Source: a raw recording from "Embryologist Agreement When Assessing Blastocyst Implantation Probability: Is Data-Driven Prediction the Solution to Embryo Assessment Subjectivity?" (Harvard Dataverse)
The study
Time-lapse recordings, each of one human IVF embryo, were graded for implantation probability by embryologists and by a model. The collection supports a study of how far embryologists agree and whether data-driven prediction could reduce subjectivity. There are no treatment or control groups. This embryo's grade and outcome are not given.

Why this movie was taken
It is one recording of many, not chosen for any event, so it may be uneventful. One living embryo lies in a round culture microwell of a time-lapse incubator (EmbryoScope-type, inferred); the large ring is the well wall. Grey is label-free transmitted light at one focal plane, with no fluorescent marker, so out-of-focus parts are unclear. 460 frames, about 15 min apart, from 0.5 to 115.5 h on the instrument's clock (zero inferred to be insemination); frame 100 = 25.3 h, 200 = 50.3 h, 300 = 75.3 h, 400 = 100.5 h. Pixel size, insemination method and culture conditions are unknown; no stimulus is recorded. Made from compressed video, shrunk from 500 to 360 px, corner labels blanked, one fixed contrast, no registration. Abrupt whole-field shifts of position, focus or brightness are probably from the instrument or dish handling.

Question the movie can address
What changes can be seen in this embryo over the recording, and when?

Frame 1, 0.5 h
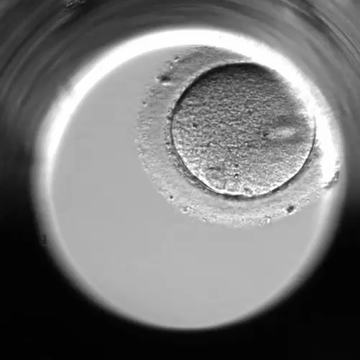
The system is a single human egg at the very start of development, apparently just inseminated. The large, round, granular ooplasm holds the mitochondria, maternal mRNA and proteins that must run the first days, because in human embryos the major activation of the genome comes only around the four- to eight-cell stage. Around it lies the zona pellucida, the thick glycoprotein coat that normally keeps the later blastomeres together; small remnants, probably of cumulus cells, cling to its outer surface.

The egg is still one undivided cell. Its smooth membrane lies close to the zona, leaving little perivitelline space, and no pronuclei are visible, as expected before the sperm and egg chromatin have decondensed and been enclosed in envelopes. No polar body can be identified in this plane, so the meiotic stage cannot be read directly. A pale, tapered streak runs inward from one side and ends near a dark speck. With the cumulus already stripped, it may be a sperm-injection track, but that is a guess.

The recording will test whether this egg completes meiosis, forms pronuclei, cleaves, compacts and makes a blastocyst, and when, or whether it stalls.

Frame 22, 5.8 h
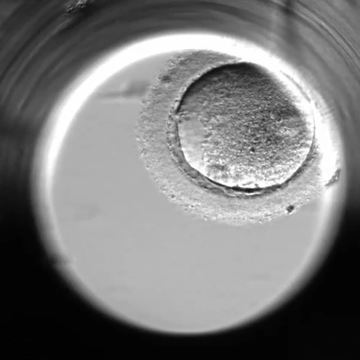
The egg is probably activated and reorganising its cytoplasm, though it is still one cell with no pronucleus visible in this plane. The cell has drawn in slightly, by roughly 5% in diameter, opening the perivitelline space on its lower side from about 2.3 h. A small, flattened body appears there at that time, and traces of it remain. Between 4.3 and 5.0 h the cortex beside it is briefly ruffled by small lobes. It may be a polar body, and the timing would suit completion of meiosis II, but a clean extrusion was not seen, the lobes could be moving granules, and the first polar body was never located, so this is uncertain.

The clearest change is late: between 4.0 and 5.0 h, granular cytoplasm leaves the cortex on one side, and the smooth, clear zone is sharper by 5.8 h. In other human zygotes, such a halo is taken as a sign of microtubules moving cytoplasmic components inward (PMC8620661), probably by the sperm aster and often around pronuclear formation; the same is likely here. The pale streak lost its sharp, tapered form early, leaving a diffuse patch, which fits a closing injection track without proving it.

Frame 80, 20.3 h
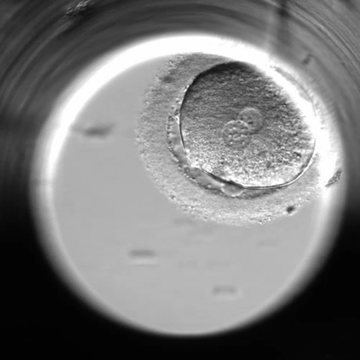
The egg has become a zygote with two pronuclei, the pattern expected of normal fertilisation: one egg and one sperm chromosome set, each in its own envelope. Both are faintly visible by 8.3 h, already close together beside the former clear zone, where granular cytoplasm has returned. The pair then moves to the cell centre by about 15.5 to 17.8 h, growing by roughly a quarter in diameter. In other zygotes, microtubules and dynein bring pronuclei together and centre them; the same is likely here, with DNA replication probably under way.

The pronuclei turn as a pair, overlapping around 17.8 h and lying obliquely side by side at 20.3 h; the overlap is not fusion. Nucleolar precursor bodies are now distinct, most clearly in the lower one. Both envelopes are intact, so mitosis has not begun.

A rounded body in the wider perivitelline space strengthens the polar-body reading, though the number remains unclear. The pale streak faded after 10.5 h.

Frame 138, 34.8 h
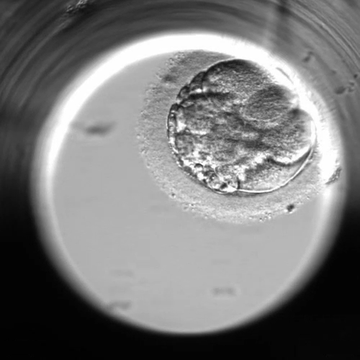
The zygote has entered its first mitosis and is dividing irregularly, with a violent burst of fragmentation. By 27.6 h the two pronuclei are still together, and their nucleolar precursor bodies have gathered toward the shared interface. In other human zygotes, chromatin clusters there with the nucleoli before the spindle forms. Both pronuclei are last visible at 28.1 h and gone at 28.3 h, so their envelopes have probably broken down in between. The cell stays undivided for about two hours, with one side flattened and indented since 27.6 h, suggesting altered cortical tension.

The cortex puckers at 30.6 to 30.8 h, and by 31.1 h about half the cell has broken into blebs beside a smoother body. Much of the blebbed mass is drawn back by 32.1 h, leaving small blebs along that side. Furrows then cut off a lower body at 32.3 to 32.6 h and divide the upper mass at 33.8 to 34.1 h. By 34.8 h several unequal masses overlap, and fragments crowd that side of the zona. Unstable actomyosin contraction around a disordered or multipolar spindle could produce this, but no spindle is visible. The masses may include more than two blastomeres, suggesting direct cleavage into three or more cells, but nuclei are not clear enough to distinguish blastomeres from large anucleate fragments.

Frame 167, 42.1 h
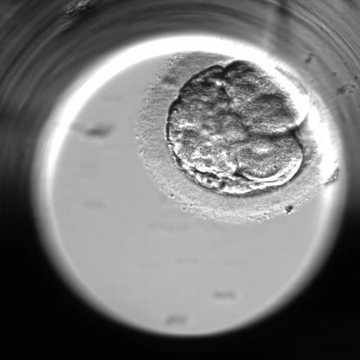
The embryo settles after its chaotic first cleavage, then changes shape again, perhaps as a second round of division begins. Between 34.8 and 36.3 h the masses rearrange: a smooth, granular body spreads against the zona beside the fragmented mass, and a lens-shaped body lies wedged between it and the upper body. This arrangement then largely holds until about 41.6 h, consistent with interphase, though no nucleus is clear. Its persistence favours at least three large bodies, without proving that each is a nucleated blastomere.

The fast change comes in about half an hour, between 41.6 and 42.1 h. The spread body draws away from the zona into a smaller, rounder profile, reopening perivitelline space, while boundaries within the upper mass shift. Cortical actomyosin tension probably drives the rounding, as in cells entering or completing mitosis, but contraction or rotation without division is possible; no spindle or furrow is resolved.

Many marginal blebs become flatter and less distinct, perhaps by resorption or compression, though heavy fragmentation remains.

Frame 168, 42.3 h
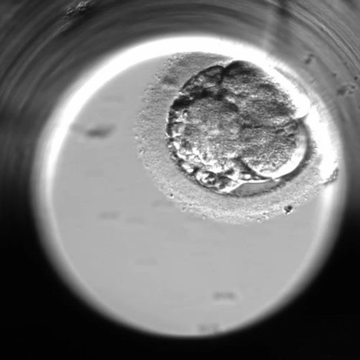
The embryo is contracting and rearranging quickly, which strengthens the case that at least one large body is in or near mitosis. Within about 15 minutes, the lower body on the well-wall side pulls further from the zona, leaving a clear crescent of perivitelline space. A broad, rounded, finely granular body becomes distinct in the formerly jumbled fragmented side. The smooth curved boundary between the upper and lower bodies becomes a straighter cleft lined by small blebs. The zona and its attached debris barely move, so a whole-embryo rotation or large focus shift is unlikely.

Rising actomyosin tension probably rounds these bodies and loosens contacts. A new furrow is possible, but neither spindle nor nuclei are visible, and cells sliding past one another could expose the same boundaries.

Fragments stand out again around the rounded body, so their earlier flattening was more likely compression or concealment than resorption.

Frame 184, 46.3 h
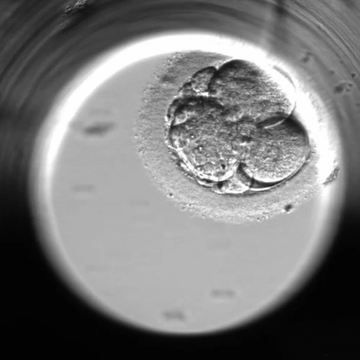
The embryo resolves its rapid contraction into three clear large blastomere-like bodies, then relaxes, as expected after a round of cytokinesis. Between 42.3 and 43.6 h the jumbled boundaries become deep, smooth clefts, with the left and lower bodies each rounding up beside the larger upper one. From 44.3 h change is slower: the lower body broadens and spreads back against the zona, and its margin overlaps the upper body in a lens-shaped zone. Falling cortical tension and renewed contact, probably helped by E-cadherin, would produce this after mitosis.

About three large bodies were already suspected, so a net gain in cell number is not proven; another cell may lie out of focus, and no nucleus is clear.

Small blebs along the left side become fewer, leaving larger, smoother fragments, including a wedge between the left and lower bodies. Because this persists to 46.3 h, resorption or fusion of fragments again becomes plausible, contrary to my last note, though some may have moved out of plane. Small vesicle-like spots appear in or over the left body.

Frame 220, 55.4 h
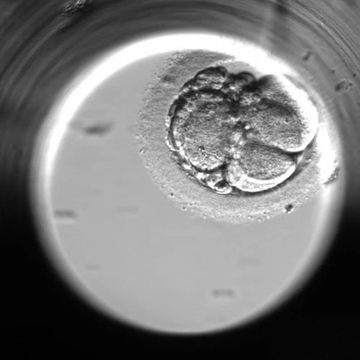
The embryo spends most of these nine hours rearranging its blastomeres, with no cytokinesis clear in this plane, which fits a long interphase. The upper body slides along the zona on the well-wall side, toward and partly over the lower one, whose exposed profile shrinks by 55.4 h. Their lens-shaped overlap fades by 50.9 h, leaving a sharp, gently curved cleft. The left body keeps its place, with its paired vesicle-like spots nearly stationary, so this is not whole-embryo rotation. Cortical tension and changing adhesion probably drive the sliding. From about 53.9 h the left body begins to draw its lower margin off the neighbouring fragments into a smoother arc, perhaps the start of rounding before mitosis.

As the upper body moves away, perivitelline space opens behind it. A rounded fragment is prominent there at 50.9 to 52.4 h, then several smaller bodies occupy the gap by 55.4 h. They could be newly pinched off, split from that fragment or simply uncovered.

Fragmentation therefore persists, weakening my idea of net resorption. A line across the upper body at 55.4 h may mark an overlapping cell, but no nucleus confirms it. Three large bodies remain the safest count.

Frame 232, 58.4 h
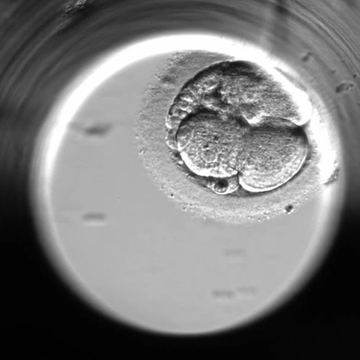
The embryo probably completes another cytokinesis, then rapidly repacks its blastomeres. By 55.9 h the left body has rounded up fully, with a sharp outline all round, and it holds this shape until 57.4 h, as cells do in mitosis. Its outline breaks up at 57.6 h, and by 57.9 h a cleft crosses it between the zona side and the embryo's centre, leaving two granular halves; the half away from the fragment-rich upper side keeps the vesicle-like spots. In dividing cells an actomyosin ring makes such a furrow, but no spindle or daughter nuclei are visible here.

By 58.4 h the spot-bearing half is a smooth, rounded body meeting a broader, fully exposed lower right body at a deep cleft. The upper mass now spreads across the former gap, covering or displacing its fragments. The other half is no longer distinct, perhaps hidden in that mass, so four or more blastomeres are likely but only three are clear. Fewer visible fragments therefore need not mean resorption. Because the zona and its debris hold still, this is movement within the zona, probably driven by changing cortical tension and adhesion.

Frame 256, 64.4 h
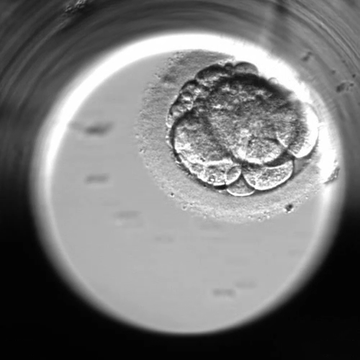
The lower right blastomere rounds up and divides, the clearest cytokinesis so far. Between 58.4 and 60.4 h it draws away from the zona into a smaller, rounder profile, opening perivitelline space, as expected of mitotic rounding by cortical actomyosin. It lengthens at 60.9 h and has two lobes by 61.1 h; by 62.4 h an indentation still separates them, with a small rounded fragment by the lower one. The lobes become distinct daughter-like bodies by 63.4 h and are further apart at 64.4 h, although no nuclei are visible.

The upper body changes last: between 63.4 and 64.4 h it rounds up, leaves a row of blebs against the zona and spreads over the cleft between the daughters and part of the left body. It may be entering mitosis, or simply sliding into the centre.

At least four large bodies are now likely, dividing asynchronously. At 58.9 h the left body is about an eighth narrower than it was before the 57.9 h cleft, which supports that division, although its sister is still not distinct.

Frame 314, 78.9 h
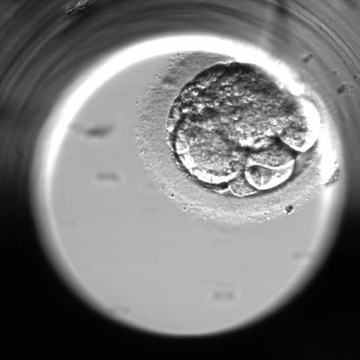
The embryo relaxes and repacks for more than 14 hours without a cytokinesis I can identify. The upper body, rounded at 64.4 h, gradually loses that outline and spreads toward the zona by 69.1 h, flattening or hiding its row of blebs. The left body expands over the spot-bearing strip beneath it, mostly between 68.4 and 69.4 h. Falling cortical tension and growing adhesion would explain both. The upper body may have divided unseen between frames, but no daughter pair emerges.

After about 70 h change is slow and local. The lower daughter-like body has shown a curved internal boundary since about 68 h, as the upper body's margin slid off it, and a rounded inclusion since 69.4 to 69.9 h. Both persist, and a clear, smooth region lies beyond the boundary at 78.9 h. This could be a vacuole, a fragment or cell overlapping it, or a new partition; no nucleus decides.

Boundaries in the upper mass blur, but deep clefts persist below, so this is not convincing compaction. Other human embryos often have about eight cells by now; the few large bodies here suggest delay or arrest, though hidden cells remain possible.

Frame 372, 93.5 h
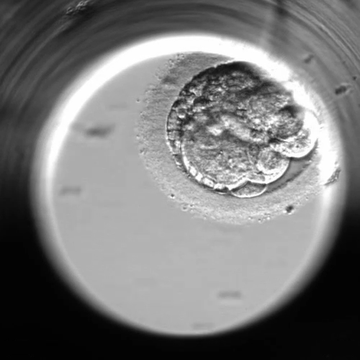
The embryo may begin a late, partial compaction, but the new contact soon reverses, and the cells then contract unevenly. Until 86.2 h change is slow and local. By 88.7 h a dark gap has opened between the upper, lower and right-hand cells, so contacts are being rearranged. By 90.4 to 90.9 h the deep cleft between the left and lower blastomeres has gone, and the two share one broad, smooth outline, with a flattened fragment left outside against the zona. E-cadherin adhesion and cortical actomyosin flatten blastomeres together in other human embryos, often around this time; here one cell overlapping another could look the same. The outline is brief: a line between the two cells is visible again from about 91.2 h, and a notched cleft by 92.2 h, so any adhesion was not yet stable.

By 93.5 h the central gaps have closed, but smaller rounded lobes bulge on the well-wall side and perivitelline space widens beside them. These could be new daughters or cells resisting compaction; no furrow or nucleus decides. Many fragments stay outside.

The clear region in the lower cell changed shape repeatedly and is now gone, making a stable cell partition less likely. Renewed remodelling also weakens my suggestion of arrest.

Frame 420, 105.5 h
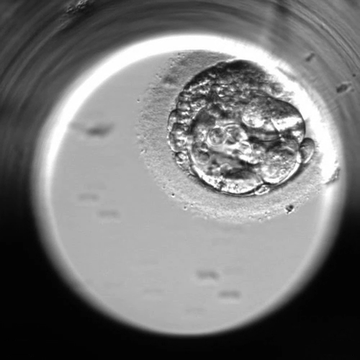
The embryo reopens its contacts, probably divides further, compacts more convincingly, and is probably now starting to cavitate. The lower cells share a smooth outline again at 94.2 h, but a deep cleft divides them from 94.4 h, so these early contacts are transient adhesion or simple overlap. The left blastomere then rounds into a sharp sphere at 94.7 to 95.2 h, and by 96.9 h smaller, overlapping bodies occupy its place; mitosis is likely, although no furrow or nucleus was caught. By 97.5 to 99.5 h more small cell-like bodies meet at clefts. From 99.5 to 101.5 h these clefts flatten, as expected when E-cadherin adhesion and actomyosin pull cells together.

By 103.5 h a smooth, continuous margin encloses the lower and well-wall sides, with clear spaces and thin, taut boundaries inside; the spaces are larger and more contrasted by 105.5 h. In other blastocysts, outer trophectoderm cells seal tight junctions and pump sodium inward, drawing in water. The same is likely here, though vacuoles could look similar, and the paired round bodies inside may be vacuoles or trapped fragments. Many fragments remain excluded against the zona. The embryo has not expanded, and no inner cell mass is distinct. Arrest now looks unlikely.

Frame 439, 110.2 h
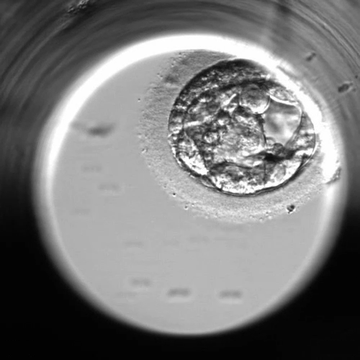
The embryo is now very probably an early blastocyst that inflates, collapses and refills, which favours a fluid-filled blastocoel over the vacuoles I kept open. From 105.5 to 107.2 h the clear spaces enlarge and the outer cells stretch thin, including a crescent-shaped cell on the lower, well-wall side. Shrinkage is under way at 107.5 h, and by 107.7 h the cavity has gone and the cells have drawn back from the zona there, leaving perivitelline space and a rounded fragment. A leak through tight junctions, perhaps opened by actomyosin contraction or a dividing cell, would drain it within about half an hour; no rupture is visible.

Recovery is quick: cells regain the zona by 108.7 h, an angular clear space appears by 109.0 h, and it is clearly larger at 110.2 h. Trophectoderm sodium pumping, with water following, probably drives this, so the epithelium must be largely resealed.

Marginal fragments are pressed flatter. The granular central mass may include inner cell mass, but could also hold trapped fragments, and the zona has not clearly thinned.

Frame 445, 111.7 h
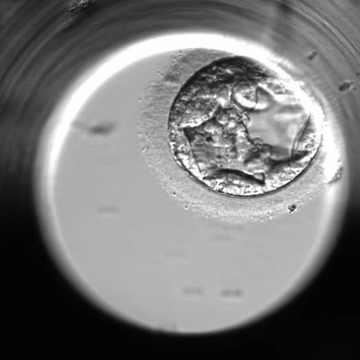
The early blastocyst keeps refilling without another collapse, and fluid pressure is now reshaping the whole embryo. The blastocoel on the well-wall side enlarges steadily from 110.2 to 111.7 h, stretching its bordering cells into thin, taut walls. From about 110.7 h a second, angular, clearer region opens on the opposite, lower side, and by 111.2 h sharp corners and straight edges frame it. These corners probably mark where cell junctions or bridges resist the pressure. The two spaces may be one cavity with the granular mass lying across it, or separate pockets still to merge.

The sustained gain supports a resealed trophectoderm that pumps sodium and draws in water. The embryo's outline becomes smoother and a few percent wider, with marginal cells and fragments pressed against the zona, so real expansion may be starting, although the zona is not clearly thinner.

A small round body at the cavity's lower edge, distinct from 110.5 h, is probably a fragment or vesicle. The central mass is drawn into a narrower band, but a compact inner cell mass is still not identifiable.

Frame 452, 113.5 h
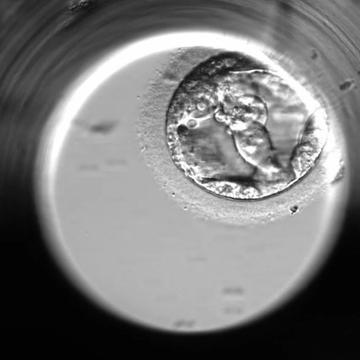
The blastocyst is now truly expanding, as fluid pressure stretches its wall and pulls the central cells into a narrow bridge. Its outline widens by about 5%, mostly after 112.2 h, with no collapse, so the trophectoderm is probably still sealed and pumping. The zona is at most slightly thinner.

The lower pocket clears quickest between 112.0 and 112.7 h, when the granular cells retreat behind a smooth, curved edge. By 113.2 h the shelf of cells under the well-wall cavity has also pulled back, letting that space reach further toward the zona. What remains between the two is a column tied to the upper mass and, by a thinning foot, to the opposite wall. By 113.5 h its upper part has rounded into a lobed cluster, probably because adhesion and cortical tension gather cells as anchors stretch or release.

In other blastocysts, strands can link the inner cell mass to distant trophectoderm. This cluster could therefore include inner cell mass, but small round bodies beside it suggest that fragments are trapped there too. Whether the spaces connect out of plane remains unclear.

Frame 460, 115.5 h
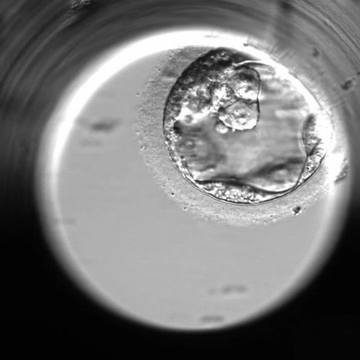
The blastocyst breaks its cellular bridge and now has one broad blastocoel in this plane, resolving whether the two spaces were connected here. The column still reaches the opposite wall at 114.0 h; at 114.2 h its foot has parted or hangs by a thread, leaving a mound of cells on that wall. The freed end is pointed at 114.5 h, blunt by 114.7 h, and drawn back into the upper mass by 115.5 h. This fast-then-slower recoil suggests that expansion stretched the bridge until adhesion failed, after which cortical tension rounded its cells.

The mound flattens into the trophectoderm, while the outline widens another 4 to 5% without collapse. The zona's outer edge barely moves on the side away from the well wall, so its wall there is now modestly thinner, by about a tenth since 113.5 h.

The retracted cells form a lobed cluster, probably including inner cell mass, but it is loose, and a small round body at its tip may be a bleb or fragment. The recording ends with an expanding blastocyst, still unhatched, despite irregular early cleavage and heavy fragmentation.

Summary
A fertilised human egg develops by dividing its stored cytoplasm, joining its blastomeres through adhesion and cortical tension, then building an epithelium that pumps fluid inward. This embryo had two pronuclei faintly visible by 8.3 h. They centred by about 15.5–17.8 h and disappeared between 28.1 and 28.3 h. Its first cleavage (30.8–34.8 h) was irregular, beginning with a burst of blebbing by 31.1 h and probably producing three large bodies. Contraction and rounding at 41.6–43.6 h suggest further mitosis, another body rounded up and was probably cleft at 55.9–57.9 h, and one blastomere divided visibly, becoming two-lobed at 61.1 h. Slow repacking followed. A smooth contact near 91 h lasted about an hour, so it was transient or an overlap, but contacts flattened more convincingly at 99.5–101.5 h.

Clear spaces appeared by 103.5 h, and the cavity collapsed between 107.2 and 107.7 h, then refilled. This behaviour fits a blastocoel filled by trophectoderm sodium transport, a mechanism known from other work. Expansion, clearest from 112.2 h, accompanied rupture of a cellular bridge at 114.0–114.5 h. At 115.5 h the embryo is an expanding, unhatched blastocyst, with a loose cluster that probably includes inner cell mass.

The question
The movie answers the question partly: the sequence of stages is clear, but exact cell numbers are not. The undivided egg at 0.5 h, paired pronuclei at 20.3 h, irregular masses at 34.8–42.1 h, and blastocyst with a broad cavity at 115.5 h show the main transitions. The frames from 60.4 to 64.4 h show the clearest cytokinesis; those at 107.2, 107.7 and 110.2 h show collapse and recovery. Overlap, fragments and one focal plane hide nuclei and possible cells, so the second cleavage round, the 57.9 h cleft, the late divisions near 95–97 h and compaction onset remain uncertain. Polar-body number, ploidy and implantation potential cannot be determined here.

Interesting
1. The embryo made a blastocyst after irregular cleavage, while many fragments stayed outside the compacting cells (58.4, 105.5 h). Exclusion might remove abnormal material, or merely lose cytoplasm. The exclusion is fairly certain; its benefit is a guess. Live chromatin and membrane imaging, followed by sequencing of fragments and blastocyst cells, would test it.

2. The cavity emptied within about 30 minutes and was visibly refilling by 109.0 h. The collapse is clear; a brief junctional leak is probable, but its trigger is unknown, and the mechanism of spontaneous collapse is unsettled in other blastocysts too (PMC10546075). Imaging ZO-1, myosin and a tracer in donated research embryos, with sodium-pump or myosin inhibition, would separate leakage, contraction and refilling.

3. A bridge across the blastocoel broke at 114.0–114.5 h, recoiled and joined the upper cluster. Rupture under tension is likely; whether it moved inner-cell-mass cells or merely detached trophectoderm is unknown. Laser-cutting comparable bridges and measuring recoil would test tension, while cell tracking with NANOG and GATA3 staining would identify fate.

